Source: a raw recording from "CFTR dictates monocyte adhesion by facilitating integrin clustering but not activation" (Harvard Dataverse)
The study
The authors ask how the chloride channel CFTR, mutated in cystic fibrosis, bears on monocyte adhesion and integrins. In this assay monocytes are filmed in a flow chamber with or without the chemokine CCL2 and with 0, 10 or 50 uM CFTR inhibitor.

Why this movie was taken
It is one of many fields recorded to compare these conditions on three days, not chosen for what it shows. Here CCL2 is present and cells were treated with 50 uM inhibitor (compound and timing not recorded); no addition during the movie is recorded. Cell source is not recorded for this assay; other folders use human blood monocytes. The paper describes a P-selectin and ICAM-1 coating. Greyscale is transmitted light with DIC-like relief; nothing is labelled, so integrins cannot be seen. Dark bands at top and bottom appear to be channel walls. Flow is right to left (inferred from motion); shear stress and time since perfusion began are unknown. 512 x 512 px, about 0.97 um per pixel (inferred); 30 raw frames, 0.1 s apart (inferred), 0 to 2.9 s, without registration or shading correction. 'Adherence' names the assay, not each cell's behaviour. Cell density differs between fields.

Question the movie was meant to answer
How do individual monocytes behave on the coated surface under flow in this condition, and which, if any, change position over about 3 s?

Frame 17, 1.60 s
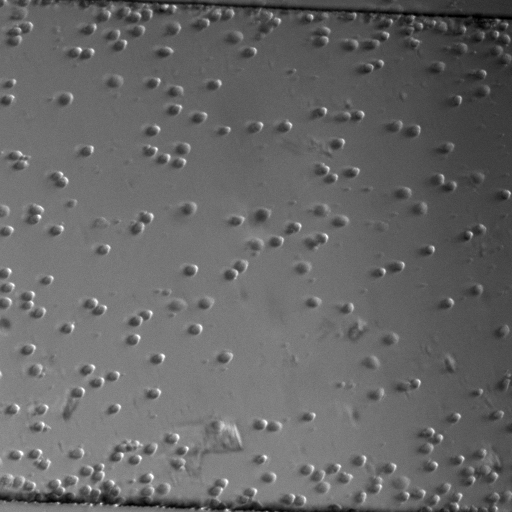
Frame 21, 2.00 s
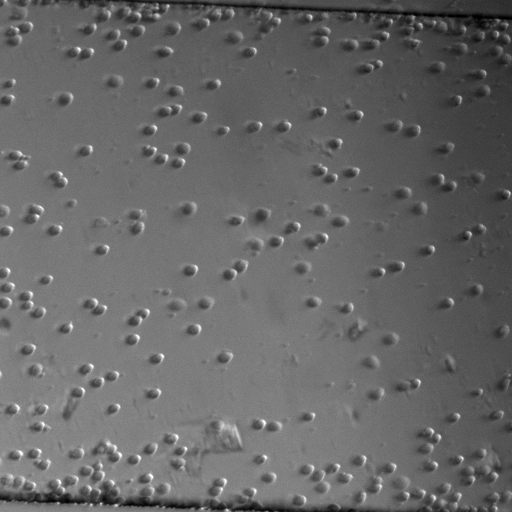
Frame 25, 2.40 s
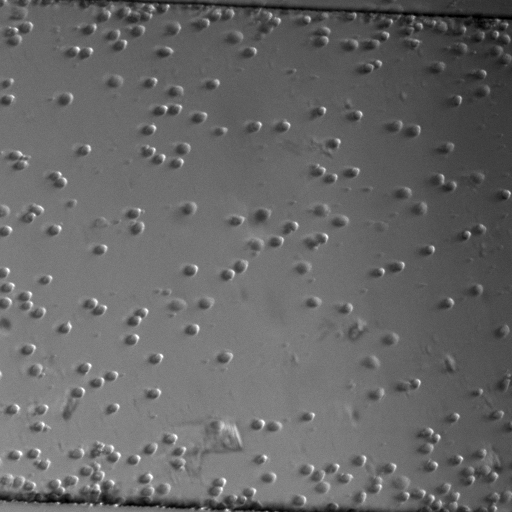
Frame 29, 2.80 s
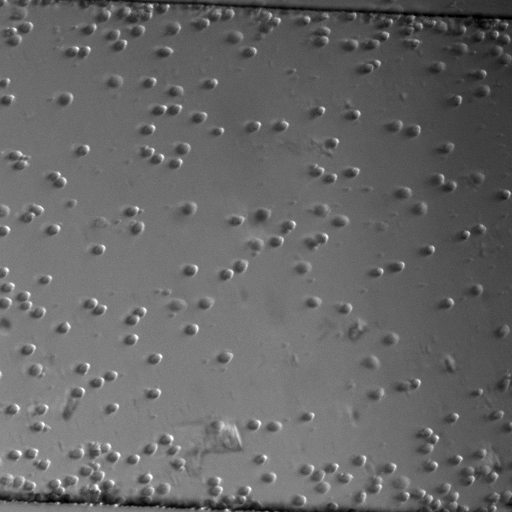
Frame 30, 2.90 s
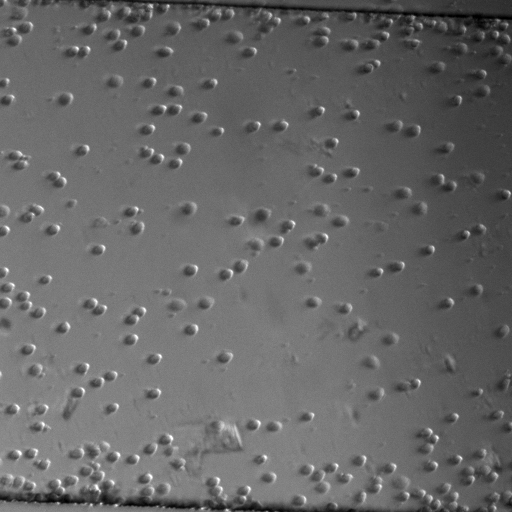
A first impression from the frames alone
Detached monocyte is braked from free flight to a crawl beside a held cell, then parts from that cell without being lost. Seen: the cell blurs at 1.6 s and leaves a streak at 1.7 s (at least 1.2 mm/s). A new blurred body at 1.8 s, sharp at 1.9 s, lies against a fixed monocyte on the same flow lane. It then slips about 5 µm (mostly 2.1-2.2 s) and creeps on until the outlines barely touch, while the fixed cell does not move. Known: L-selectin binding PSGL-1 supports secondary capture by adherent leukocytes. Inference: the held cell may provide the first brake, with load then passing to the captured cell's own surface bonds or to an unresolved membrane tether. A two-step capture completed within a few tenths of a second would be a useful mechanistic case. Identity across the streak is very likely but not proven.

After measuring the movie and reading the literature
Loose white cell stops behind a stuck one
In one event, a monocyte torn loose by flow travelled about 174 micrometres in roughly a fifth of a second, stopped against the downstream side of a stuck cell, slid a few micrometres clear of it and stayed on the surface until the clip ended; what stopped it cannot be seen.

The tests that would show why this cell stopped (blocking, membrane dye, faster film, inert obstacles, a count of cells that pass without stopping) could not be or were not run. What follows is a confirmed event with an untested cause.

In the upper mid-channel one monocyte leaves its neighbour, travels about 174 um and stops against another held monocyte without being lost before the clip ends. Drift is under half a pixel and no frames repeat; the cell's loss and arrival are visible in raw frames, so neither projection nor averaging made them. Its contrast falls to 0.58 in frame 17 and to zero in frame 18; a new body has 0.48 of full contrast in frame 19 and all of it in frame 20. Smear, streak and trail join end to end, which makes identity close to certain. Streak speed is about 1.16 mm/s.

After stopping, the cell moves into the flow line behind the held cell, slips 4.7 px over frames 21-24 and then creeps. The held cell's rim stays still. The first position is poorly matched (0.64), so the early swing is less certain than the slip. A possible short linger beside an upstream cell rests on poor fits and is only a lead.

Across six movies, 5 of 5 hand-picked arrests from longer flight ended in contact with a held cell, 4 of 5 downstream, where random free positions would be downstream 4-6.5% of the time. Against this, one stopped upstream, three of the five are in one movie, three of six movies gave none, and two short hops stopped with no cell in contact, making 5 of 7 and 4 of 7. Random lanes of the same length meet a held cell 88% of the time. The two movies with repeats differ in CCL2 and dose; no condition effect was tested.

Downstream capture by an adherent leukocyte is already in print: PMC3281875 describes it for tumour cells behind adherent neutrophils, with a fall in drag. Stepwise slips from breaking tethers are known in neutrophils (PMC4928115). What remains is one clear example of a detached monocyte re-stopping beside another and parting from it. Shelter behind the cell, a cell-cell bond and a chance surface tether all remain open; L-selectin/PSGL-1 is neither shown nor excluded. The source paper could not be opened; its record does not mention this.

Verdict: observation confirmed, mechanism cannot be told, low to moderate interest.

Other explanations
1. Collision and shelter only, no cell-cell bond, then surface capture. About 35%. For: published drag fall behind an adherent cell, movement into the wake. Against: no inert-obstacle control.
2. Cell-cell bond or tether (L-selectin/PSGL-1 or other) gave the first brake. About 30%. For: early move around the held cell, slip later. Against: a surface anchor upstream would look the same; no tether resolved; the frame 19 position is weak. (1 and 2 together are the favoured account and cannot be separated here.)
3. Ordinary surface tether that happened to form beside a cell. About 30%. For: the study describes a P-selectin coating; 2 short hops stopped with no cell in contact. Against: 5 of 5 longer flights ended in contact, in a curated set.
4. A different cell arriving. About 3%; the trail is continuous.
5. Imaging or processing artefact. About 1%.

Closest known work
Nearest: PMC3281875 (opened, passages). It states that moving tumour cells in flow chambers tend to be captured by an adherent neutrophil on its downstream side, not upstream or lateral, and that drag falls in the transient aggregate. Same: collision, arrest downstream of a held cell. Differs: tumour cell and neutrophil. Left as new: only a frame-by-frame example of a detached monocyte re-stopping beside another and then parting from it; no new mechanism.
PMC4928115 (opened, passages; abstract): breaking of a tether gives a forward microjump in neutrophils rolling on P-selectin. Same: stepwise slip. Differs: no second cell.
PMC3656870 (opened, passages): THP-1 monocytic cells arrest through membrane tethers on VCAM-1. Differs: no capture by a held cell.
PMC3581448 (opened, passages): L-selectin/PSGL-1 binding; no relevant capture passage.
From memory, leads only: older work on L-selectin-dependent secondary capture of leukocytes by adherent leukocytes; two guessed ids could not be opened.

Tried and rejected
Unconstrained dwell fit (sum 2.6 frames) rejected; path-constrained fit kept only as a lead (R2 0.56 and 0.1). Automatic track starts (10, 8, 14, 6, 15 and 35 per movie) were mostly flicker, debris or touching cells; sorted by eye, which can bias the count. Tumbling around a touching neighbour (e.g. no-CCL2/no-inhibitor field 4, frame 16) and ambiguous cases such as no-CCL2+10 uM field 4 frames 9 and 22 were left out. Not run: count of passes without a stop, planted isolated arrivals to test the detector, blind second scoring, any comparison of conditions.

